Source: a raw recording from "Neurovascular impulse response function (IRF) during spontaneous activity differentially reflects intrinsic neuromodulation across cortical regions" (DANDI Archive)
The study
The authors use widefield imaging of dorsal cortex in awake, head-fixed mice to ask whether the coupling between spontaneous neuronal activity and haemodynamics depends on neuromodulators such as norepinephrine and acetylcholine. Some mice were recorded before and after noradrenergic receptor blockade.

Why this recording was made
It is one of many, not chosen for its content, and may be uneventful. It was taken 70 to 80 min after injection of the blockers in a female Thy1-jRGECO1a mouse with an implanted cannula and a window over one hemisphere; no stimulus is given. Left: population neuronal calcium (jRGECO1a; -8.0 to +18.5% dF/F). Right: total haemoglobin, i.e. blood volume from reflectance (-3.3 to +3.0 uM); dilating vessels brighten. Both show the same field, anterior up, as change from each pixel's clip median; brighter is more. Black is outside the exposed cortex. The clip covers 54 s in 181 frames, about 0.3 s apart; every second haemoglobin frame is interpolated. Images are smoothed, single cells are not resolved, vessel artefacts can remain in the calcium panel, and motion and bleaching were not corrected by the movie makers. Scale not recorded; orientation may be rotated or mirrored. Pupil, whisking and body movement were logged separately; movement rises slightly at about 6 to 8 s.

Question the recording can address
Under noradrenergic blockade, how do spontaneous calcium activity and blood volume vary over the cortex, and how are they related in space and time?

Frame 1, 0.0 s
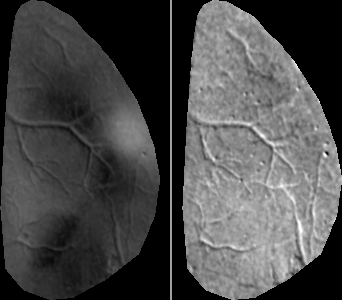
Pyramidal neurons of one dorsal cortical hemisphere, labelled by Thy1-driven jRGECO1a, are being filmed together with the pial and parenchymal vessels that supply them. When neurons spike, calcium enters and the indicator brightens; each pixel pools many cell bodies, dendrites and axons. In other work, active neurons, interneurons and astrocytes relax arteriolar smooth muscle, so local blood volume rises about a second or so later. Norepinephrine from the locus coeruleus normally acts on both sides of this link, altering neuronal excitability and constricting vessels directly. With its receptors blocked, the recording asks how closely blood volume still follows spontaneous activity.

At this moment the cortex is unevenly active. A lateral population, possibly somatosensory, has raised calcium, while the neurons just medial and posterior to it, and a separate posterior patch, sit below their usual level. Blood volume is uneven too: central and posterior cortex sit about 0.6 uM above their median, probably the remains of a dilation that began before the clip, and anterolateral cortex is slightly low. Volume over the active patch is not raised. The vascular response may simply not have arrived, but one frame cannot tell delay from weak coupling. The branching vessels have paired light and dark edges in both panels, which suggests a small brain shift, so their brightness alone is not evidence of dilation.

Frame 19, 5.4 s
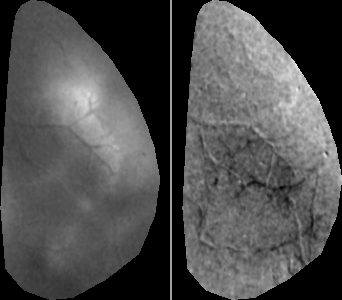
Cortical activity moves between populations as brief, local bursts, while blood volume changes more slowly. As the first lateral burst fades, medial and anteromedial neurons flare at 0.3 to 0.6 s; by 1.2 s essentially the whole hemisphere is below its median, a shared silence shorter than a second. Posterior neurons, possibly visual, rise briefly at 2.4 to 2.7 s, and a lateral-to-posterior band stays mostly quiet until about 4.2 s. Between 4.5 and 5.4 s, neurons in a broad anterolateral strip, including some that were low at the start, become strongly active together, probably by recurrent excitation, while posterior neurons are deeply silent until 5.1 s. This falls just before the logged rise in movement.

Blood volume divides the cortex. Central cortex drops from raised to about 0.6 uM below its median between 1.2 and 2.4 s and keeps falling, partly overlapping the quiet band, and fine branches there darken progressively, probably arteries constricting. Unlike the paired edges, which come and go with brain shift, this darkening builds. Anterolateral volume is already rising from about 3 s, before the large burst, so that burst cannot have started it; weaker lateral activity at 1.8 to 2.7 s might have. The posterior burst has no clear vascular counterpart, so coupling looks partial.

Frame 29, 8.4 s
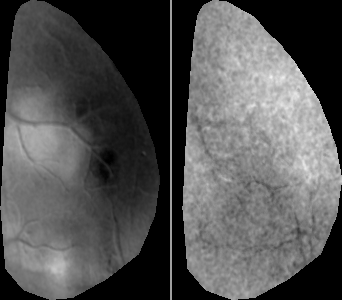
Activity sweeps from lateral to medial cortex, and the vessels follow later. As the anterolateral burst fades, neurons along a lateral-to-posterior band become active at 6.0 s. A broad medial population, possibly limb and trunk sensorimotor cortex, then rises sharply at 6.3 s and peaks at 6.6 s, around the logged movement. This could reflect spread through corticocortical connections, or movement-related input reaching areas in turn. By 8.4 s the medial neurons are declining but still raised, a posterior patch is active, and lateral cortex is well below its median. Its discrete low patches suggest local populations falling silent together, through inhibition or withdrawn excitatory drive.

Central arterial branches are darkest at 6.6 s, then fade toward baseline, probably as arteries relax. Anterolateral volume dips at 6.0 to 6.6 s, then climbs to its highest by 8.4 s, about 3 s after its burst, while its neurons are quiet. This fits delayed vascular coupling persisting under blockade, though recovery began in lateral, central and posterior cortex at the same time, so it could also have a shared cause.

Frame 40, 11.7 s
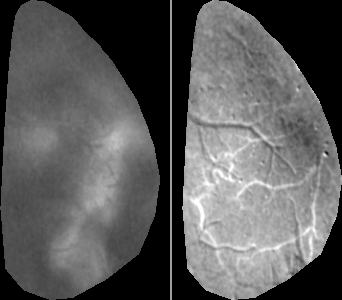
Central and posterior arteries now dilate while anterolateral blood volume falls, reversing the earlier pattern. Medial branches brighten clearly by 9.0 to 9.6 s, and by 11.7 s a connected network reaching the lateral edge is bright, including central branches that had darkened before. This strengthens their identification as arteries. The large medial trunk keeps its dark, edged look, so it is probably a vein shifted by motion. The arteries had begun to relax within about a second of the medial burst; they pass their median some 2 to 4 s after it and are still filling 5 s after it, while those neurons quieten. A slow, delayed response fits, perhaps started by the lateral-to-posterior activity that preceded the medial burst. Its wide reach also suggests conduction along arterial walls or a movement-related, systemic drive.

Neurons in the lateral band stay silent in patches until 10.2 s, with low patches also reaching posteriorly at 9.6 s. Activity then returns, anterolaterally by 10.8 s and along the lateral-to-posterior band by 11.7 s, largely where neurons had been silent. This resembles alternating down and up states, perhaps favoured by reduced noradrenergic tone or by drowsiness. Anterolateral and lateral volume is still falling as neurons there reactivate, perhaps reflecting the preceding silence.

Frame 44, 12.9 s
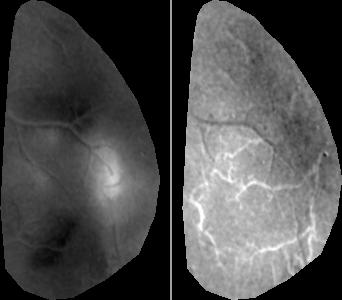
Cortical activity contracts from a broad band to one lateral population, while populations that were active moments ago fall silent. Medial neurons peak near 12.0 s, as a patch just anterior to the large medial trunk joins in. The lateral population, possibly somatosensory, then surges at 12.3 s and shrinks to a compact focus by 12.9 s. By then the posterior and anterior patches have dropped well below median, within about 0.6 to 0.9 s of being active. Blood volume does not rise to match there, so haemoglobin absorption is unlikely to explain the drop. More probably, firing ends together through adaptation, inhibition or lost recurrent drive, supporting the earlier up/down-state reading. Because jRGECO1a decays slowly, spiking may have stopped earlier than the signal shows.

The vessels barely change: the central and posterior arteries stay dilated, and anterolateral volume stays low. The lateral surge has no clear local response yet, but at under a second old it cannot test coupling.

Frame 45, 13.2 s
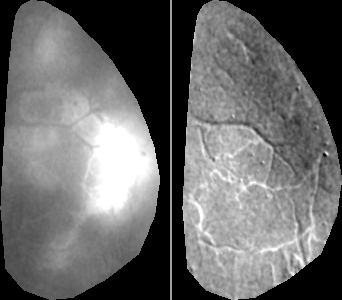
Neurons in lateral cortex fire in a massive, nearly synchronous burst that recruits much of the hemisphere. Within 0.3 s the compact focus expands forward and laterally and exceeds the display ceiling, hiding its true peak. So the contraction at 12.9 s was not the end of the event but came just before its main recruitment. Recurrent excitation, perhaps with thalamic input, probably drives this speed. Discrete anterior and posterior patches also rise, separated from the core, suggesting long-range projections as well as local spread; scattered fluorescence probably adds to the surrounding glow. The anterior and posterior populations that had just been silent are active again, so deep adaptation is a less likely cause of their silence than inhibition or lost drive.

Blood volume remains low over anterolateral cortex, including part of the burst, while some central arteries look less dilated. Sharper paired vessel edges indicate brain shift, so that apparent narrowing is uncertain. The burst is too new for a vascular response, but gives a strong coupling test over the next seconds.

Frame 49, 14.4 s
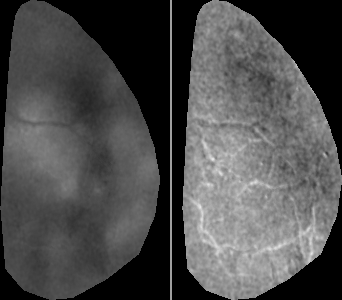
The burst spreads medially and posteriorly, then switches off in the order it was recruited. Lateral neurons hold their peak through 13.5 s while medial populations, possibly limb and trunk sensorimotor cortex, and a posterior patch, possibly visual, climb to about 13.8 s. By then the medial flank of the lateral core is already fading, and by 14.1 s it is a distinct low patch while medial and posterior neurons remain raised. At 14.4 s it joins an anterior-to-posterior low band, with only weak activity left medially. Firing probably stopped abruptly, because calcium falls from the display ceiling in a few tenths of a second, near the limit set by indicator decay. Feedback inhibition and activity-dependent potassium currents could end it, fitting a down state after intense firing.

Lateral blood volume still shows no clear rise more than a second after the burst began, and anterolateral volume remains low. The earlier delay was about 3 s, so this is not yet evidence of uncoupling. Central arteries look somewhat fainter, while the posterior arteries stay dilated.

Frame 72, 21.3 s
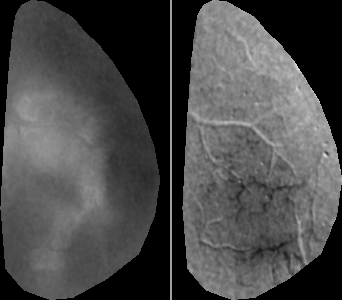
The lateral burst now gets its vascular response, after a smaller wave of firing follows it. Lateral neurons fire again at 14.7 s, and activity reaches the posterior population by 15.0 to 15.3 s before lateral cortex falls silent at 15.9 s. Lateral blood volume recovers its median by 15.0 s and peaks near 16.8 s, when lateral and central arteries, including a coiled medial branch, are strongly dilated over silent neurons. That peak comes about 3.5 s after the burst, close to the earlier delay, so coupling persists under blockade, though the smaller wave may add to it. Its reach beyond the burst's core suggests dilation conducted along arteries.

Lateral neurons stay mostly quiet until 18.6 s, with silence most widespread at 18.0 s. They reactivate at 18.9 s and more strongly at 19.5 to 19.8 s, and a medial field fires at 20.7 and 21.3 s with a lateral-to-posterior band. Meanwhile central volume falls from its 16.8 s peak, and by 21.3 s central and posterior arteries are clearly dark, beneath partly active cortex. The fall began before the 18.0 s silence, so that moment cannot have started it; the quiet period from 15.9 s could have withdrawn vasodilator drive, and post-dilation undershoot or slow vasomotion could contribute. With adrenergic receptors blocked, direct noradrenergic constriction is less likely. The large trunk brightens in both panels around 18.9 s, indicating brain shift, not dilation.

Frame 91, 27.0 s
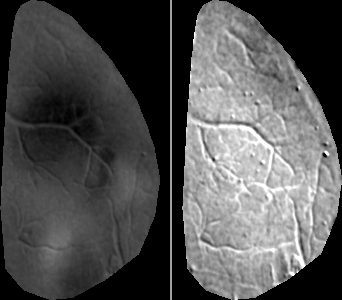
Lateral neurons burst repeatedly, 1.2 to 1.5 s apart, and the later bursts draw in medial cortex; dilation then builds as the neurons that fired fall silent. Lateral neurons exceed the display ceiling at 22.2 s and drop below median by 22.8 s, leaving only a posterior focus. At 23.4 to 23.7 s they burst again with the anterolateral and medial populations, one of the broadest events so far, then fall low at 24.6 s. A weaker lateral event at 24.9 s is followed by medial activity at 25.2 to 25.5 s, while posterior neurons stay near or below median. By 26.1 s this pattern has flipped: a posterior patch is active and the medial field has dropped. By 27.0 s anteromedial neurons are deeply below median, probably a down state after repeated firing.

Central and posterior arteries are most constricted near 21.6 s and already relaxing at 22.2 s, so the lateral burst cannot have begun this; the activity from 19.5 s onward may have. They reach median between about 24 and 25.5 s and are strongly dilated by 27.0 s, some 3 s after the broad 23.4 s event. The posterior arteries dilate although nearby neurons were only weakly active until 25.8 s, favouring conducted dilation or a shared drive over purely local coupling. Anterolateral volume instead falls from about 24.6 s, where neurons had been mostly quiet, so the vascular reversal is regional rather than global.

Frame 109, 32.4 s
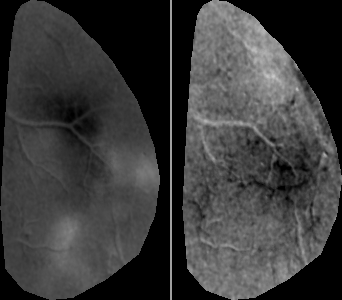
A prolonged silence in one cortical territory accompanies arterial constriction there, while a neighbouring territory bursts and gains some blood. A lateral burst at 27.3 s gives way within 0.3 s to one of the broadest silences so far, with about nine tenths of the hemisphere below median at 27.6 s. Anterolateral neurons and a lateral-to-posterior band are active again at 27.9 s. By 28.8 s central-lateral neurons have dropped out, and by 29.7 s an arc of populations, from anteromedial to posterior, is deeply below median. The central-lateral part stays silent through 31.5 s, while anterolateral neurons burst again at 30.6 s. This silence deepens as blood volume falls back, so haemoglobin absorption is a poor explanation; a long local down state is more likely.

Central arteries are still dilated at 28.8 s, when little brain shift is visible, then fade and are strongly dark by 32.4 s. Surrounding parenchyma darkens too, most where neurons had been silent, just as activity returns laterally and in a posterior patch. Volume starts to fall within about a second of the silence and keeps falling for some 3 s, as if vasodilator drive had been withdrawn. Anterolateral volume instead edges up by 30.6 to 31.5 s, about 3 s after its first burst. These opposite, spatially matched responses strengthen the case for local coupling under blockade, though slow vasomotion may contribute.

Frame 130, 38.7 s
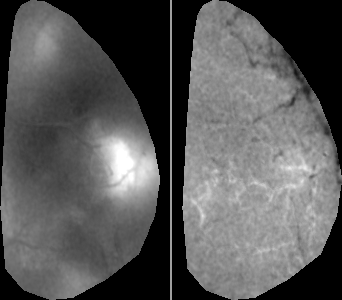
Posterior neurons keep switching between silence and activity while lateral neurons burst repeatedly, and only part of the vascular response follows. A posterior population, active at 32.4 s, is deeply low at 33.6 s, raised again by 34.5 s and low at 36.6 s. Posterior blood volume barely changes over the first flips, so these are probably true local up/down transitions. Neurons along the lateral edge fire at 33.3 s and more strongly at 34.5 s, an anterolateral focus follows at 34.8 to 35.1 s and again at 36.3 to 36.6 s, and after a near-uniform lull the lateral population fires strongly again at 38.4 to 38.7 s.

Central arteries stay constricted through the 33.3 and 34.5 s bursts, relax from about 36.6 s and are dilated by 38.7 s, some 4 s after the larger one. The newest burst is too recent to explain this. Anterolateral coupling looks weaker: its blood volume is slightly raised until about 34.8 s, yet its arteries appear constricted by 38.7 s, with little brain shift, despite activity at 33.6 to 36.6 s. Undershoot, slow vasomotion or a response still on its way could explain the mismatch.

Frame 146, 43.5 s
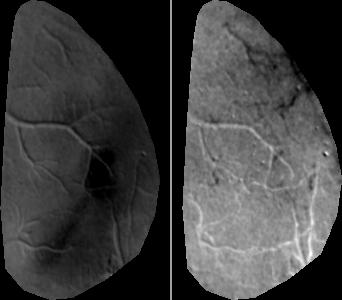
Lateral neurons fire in a second phase that moves forward and then medially, before cortical activity collapses into a hemisphere-wide silence. The lateral core dims at 39.0 s but reignites by 39.6 s, and at 39.9 s a lateral strip and the anterior neurons are strongly active together. Activity shifts anterolaterally at 40.2 s, an oblique lateral-to-medial band follows at 41.1 s, and the medial and anteromedial populations fire broadly at 41.4 s. By 42.0 s the lateral core is deeply below median while a posterior-medial population is active. Silence then takes discrete neighbouring patches and, by 43.5 s, about nine tenths of the cortex, deepest around the lateral core that had burst. This again suggests a down state after intense firing, this time widely shared and lasting over a second laterally.

Lateral and central volume peaks near 39.6 s, only about a second after the 38.7 s burst, so earlier activity must have begun this dilation. It then holds high until 42.6 s, as a delayed response to the 38.7 to 39.9 s firing would predict, and drops by 43.2 s, about a second after the lateral core fell silent. Anterolateral cortex breaks the rule: its blood volume stays low and spreads lower 3 s after its activity, making a merely delayed response less likely. Slow vasomotion or redistributed flow might oppose it. The large trunk's edged brightness in both panels indicates brain shift, which may also exaggerate the posterior vessels.

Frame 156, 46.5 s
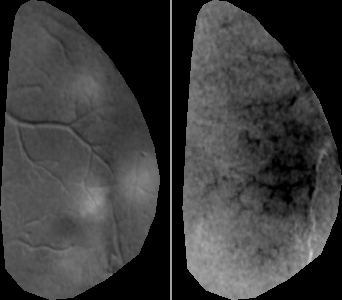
The shared silence breaks into brief, local reactivations while blood drains from the territory where silence was deepest. Small anterolateral and lateral populations fire by 44.1 s while the posterior patch stays down. At 45.0 s a larger event joins neurons around the large medial trunk with a lateral focus. By 45.9 s the whole hemisphere is below median, more completely than at 43.5 s, and the lateral core and an oblique posterior band are again the deepest parts. This repeated shape suggests populations that fall into down states together, probably through shared inhibition or loss of common drive. By 46.5 s central-lateral, lateral-edge and anterolateral populations are active again.

Lateral and central blood volume passes below its median by 43.8 s, within about 2 s of the lateral core falling silent, and keeps falling; by 46.5 s central arteries and surrounding parenchyma are strongly dark while the trunk's edges have faded, so shift cannot explain it. Such a slow, deepening fall fits withdrawn vasodilator drive, although slow vasomotion could contribute. Posterior volume starts falling later and less, despite the silent band, so the match is again regional. The 45.0 s event is too recent to judge.

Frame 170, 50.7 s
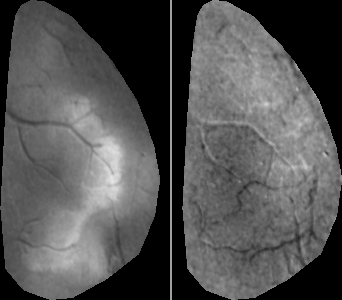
Lateral cortex recovers from the shared silence in a series of large bursts that reach backward, and regions regain or lose blood according to their recent activity. At 47.1 s posterior neurons fall deeply silent in discrete patches. At 48.0 s lateral and anterolateral populations fire strongly together, saturating the display laterally at 48.3 s, then collapse by 48.9 s, with posterior neurons deeply silent again. At 49.2 s a second event lights an arc from the lateral core to the posterior population, possibly visual; the lateral part wanes while posterior neurons climb to exceed the display ceiling at 49.8 s. By 50.7 s the lateral core is active again together with posterior neurons, suggesting recurrent exchange along this band.

Central-lateral blood volume is lowest near 47.4 s and begins recovering by 48.0 to 48.6 s, too soon for the new burst alone; the 45.0 and 46.5 s events probably contribute. Anterolateral and lateral volume is back at or above median by 50.1 to 50.7 s, 2 to 3 s after the burst, so coupling reappears anterolaterally, where it had failed. Posterior volume instead stays low and its arteries remain dark beneath active neurons, fitting a delayed response to their earlier silence, though slow vasomotion could contribute. The large trunk's brightness may reflect venous filling or brain shift.

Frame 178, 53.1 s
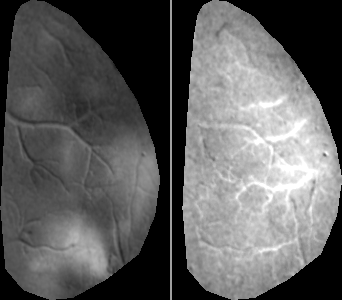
Lateral cortex swings from silence to a massive burst and back, while its arteries dilate in response to the burst before. Activity passes from the lateral core to posterior neurons, possibly visual, by 51.0 s. By 51.6 s the lateral core is deeply below median, with a posterior focus still active. A lateral focus reignites at 51.9 s and exceeds the display ceiling at 52.2 s, recruiting anterior and posterior populations, then largely collapses by 52.8 s. Such rapid recovery argues against lasting adaptation and suggests recurrent excitation released from inhibition or restarted by thalamic input.

Lateral branches dilate first, clearly by 51.9 s; central arteries follow, and posterior arteries brighten by 53.1 s. This order matches the earlier lateral-to-posterior activity, with lags of roughly 2 to 4 s, supporting preserved coupling under blockade. The 52.2 s burst is too recent to have started it. Dilation persists when shift-related edges soften, but its rise across most of the cortex suggests conducted dilation or a shared drive too.

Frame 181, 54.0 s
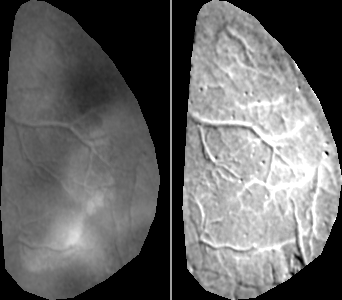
Lateral cortex bursts yet again, about 1.2 s after its last burst, and activity then passes backward to posterior neurons, possibly visual. The lateral core exceeds the display ceiling at 53.4 s. By 53.7 s the core has dimmed and activity forms an arc around a less active central-lateral population, with anterior and anteromedial neurons still raised, while the posterior ones fall low. At 54.0 s a small patch persists at the arc's posterior end, beside a newly active posterior focus, and an anterolateral patch is low. This repeated lateral-to-posterior order suggests propagation through corticocortical connections, though sequential thalamic input could produce it too.

Lateral and central arteries stay dilated, probably from the bursts before 52.2 s, with that burst perhaps now adding to it, and lateral volume is levelling off. The large trunk's paired edges at 53.7 s indicate brain shift, and the clip ends only 0.6 s after the newest burst, so its response goes unseen. Overall, the clip supports delayed, regional but incomplete coupling under blockade; on its own it cannot show what the blockers changed.

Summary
Cortical pyramidal neurons excite one another locally and over long range, and active tissue relaxes its arteries after a delay. In this clip, neurons alternated between brief bursts and silences, while blood volume swung slowly, roughly every 12 s. Lateral cortex, possibly somatosensory, burst most strongly (13.2–13.8, 22.2, 23.4, 34.5, 38.4–39.9, 48.0–48.6, 52.2 and 53.4 s); a medial population dominated at 6.3–6.9 s. Activity often spread medially or backward, then gave way to silence, briefly covering nearly the whole hemisphere (1.2, 27.6, 29.7 and 45.9 s) and lasting longest in lateral cortex (28.8–31.8 and 42.0–44.1 s). Central arteries darkened early, dilated by 11.7 s and again by 16.8 s, about 3.5 s after the great lateral burst began. They constricted by 21.3 s, dilated by 27.0 s, constricted by 32.4 s, were dilated from 38.7 to 42.6 s, constricted by 46.5 s and dilated again from 51.9 s. Anterolateral volume moved oppositely through much of the first half, and in step later. Local vasodilator signals probably contribute. Conducted dilation, which can travel over 1 mm along mouse arteries (PMC12337775), slow vasomotion or a shared drive could extend responses beyond active tissue.

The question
Partly answered. Under blockade, calcium varied as sub-second regional bursts and silences, and blood volume as slower, artery-centred rises and falls. Blood volume followed calcium in the same place, with correlation peaking at a 3.3–3.9 s lag over the field (mean r 0.37; at most 0.17 when the traces were shifted against each other). The lag was about 3.5 s laterally and 4–4.5 s centrally and medially. The match was only modestly local (0.37, against 0.26 between different places), and weak or unclear in anterior, posterior and far anterolateral cortex. Some volume changes began too soon to be caused by the burst or silence nearest them (22.2, 39.6 and 48.0–48.6 s).

A second blockade clip from this mouse behaves alike (lag about 4 s). Its pre-injection clip has smaller calcium and blood volume swings and an earlier, weaker peak (under 1 s, r 0.23). That suggests slower, larger swings under blockade, but it is one clip per condition, and the mouse was also more aroused before injection (pupil about 28% of eye diameter against 15%, more whisking and movement). Drowsiness or sleep could produce much the same picture: in head-fixed mice, NREM sleep enlarges blood volume oscillations and tightens their link to neural activity (PMC7758068). With only about four slow cycles, aligned rhythms and vasomotion also remain possible, and brain shift distorts vessel edges.

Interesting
1. Discrete populations fell silent together in recurring shapes, notably the lateral core and an oblique posterior band (29.7, 43.5 and 45.9 s). These could be modular down states, perhaps favoured by low noradrenergic tone or sleep. The recurrence is fairly clear; the mechanism is uncertain. Fluorescence was already corrected for haemoglobin absorption, though residual error is possible. Test with laminar electrodes, EEG and EMG sleep scoring, and state-matched pre-blockade recordings.

2. Activity passed from lateral to posterior cortex repeatedly (14.7–15.3, 49.2–49.8, 50.7–51.0 and 53.4–54.0 s); across the clip, posterior calcium matched lateral calcium better after a delay of 0.3–1.5 s than before it. This could be corticocortical propagation or sequential thalamic input. The order is moderately certain, though 0.3 s sampling is coarse for cortical waves; the route is unknown. Test with faster imaging and by silencing the lateral core or thalamus.

3. Anterolateral blood volume opposed central volume in the first 27 s (correlation about -0.4 to -0.5 at its lateral edge) and again around 31–42 s, but fell and rose with it after 43 s. Separate arterial territories might redistribute flow or oscillate out of phase. The change of relation is measurable, its cause speculative. Test by imaging arteriole diameter and flow in both territories, with motion correction and local neuronal silencing.

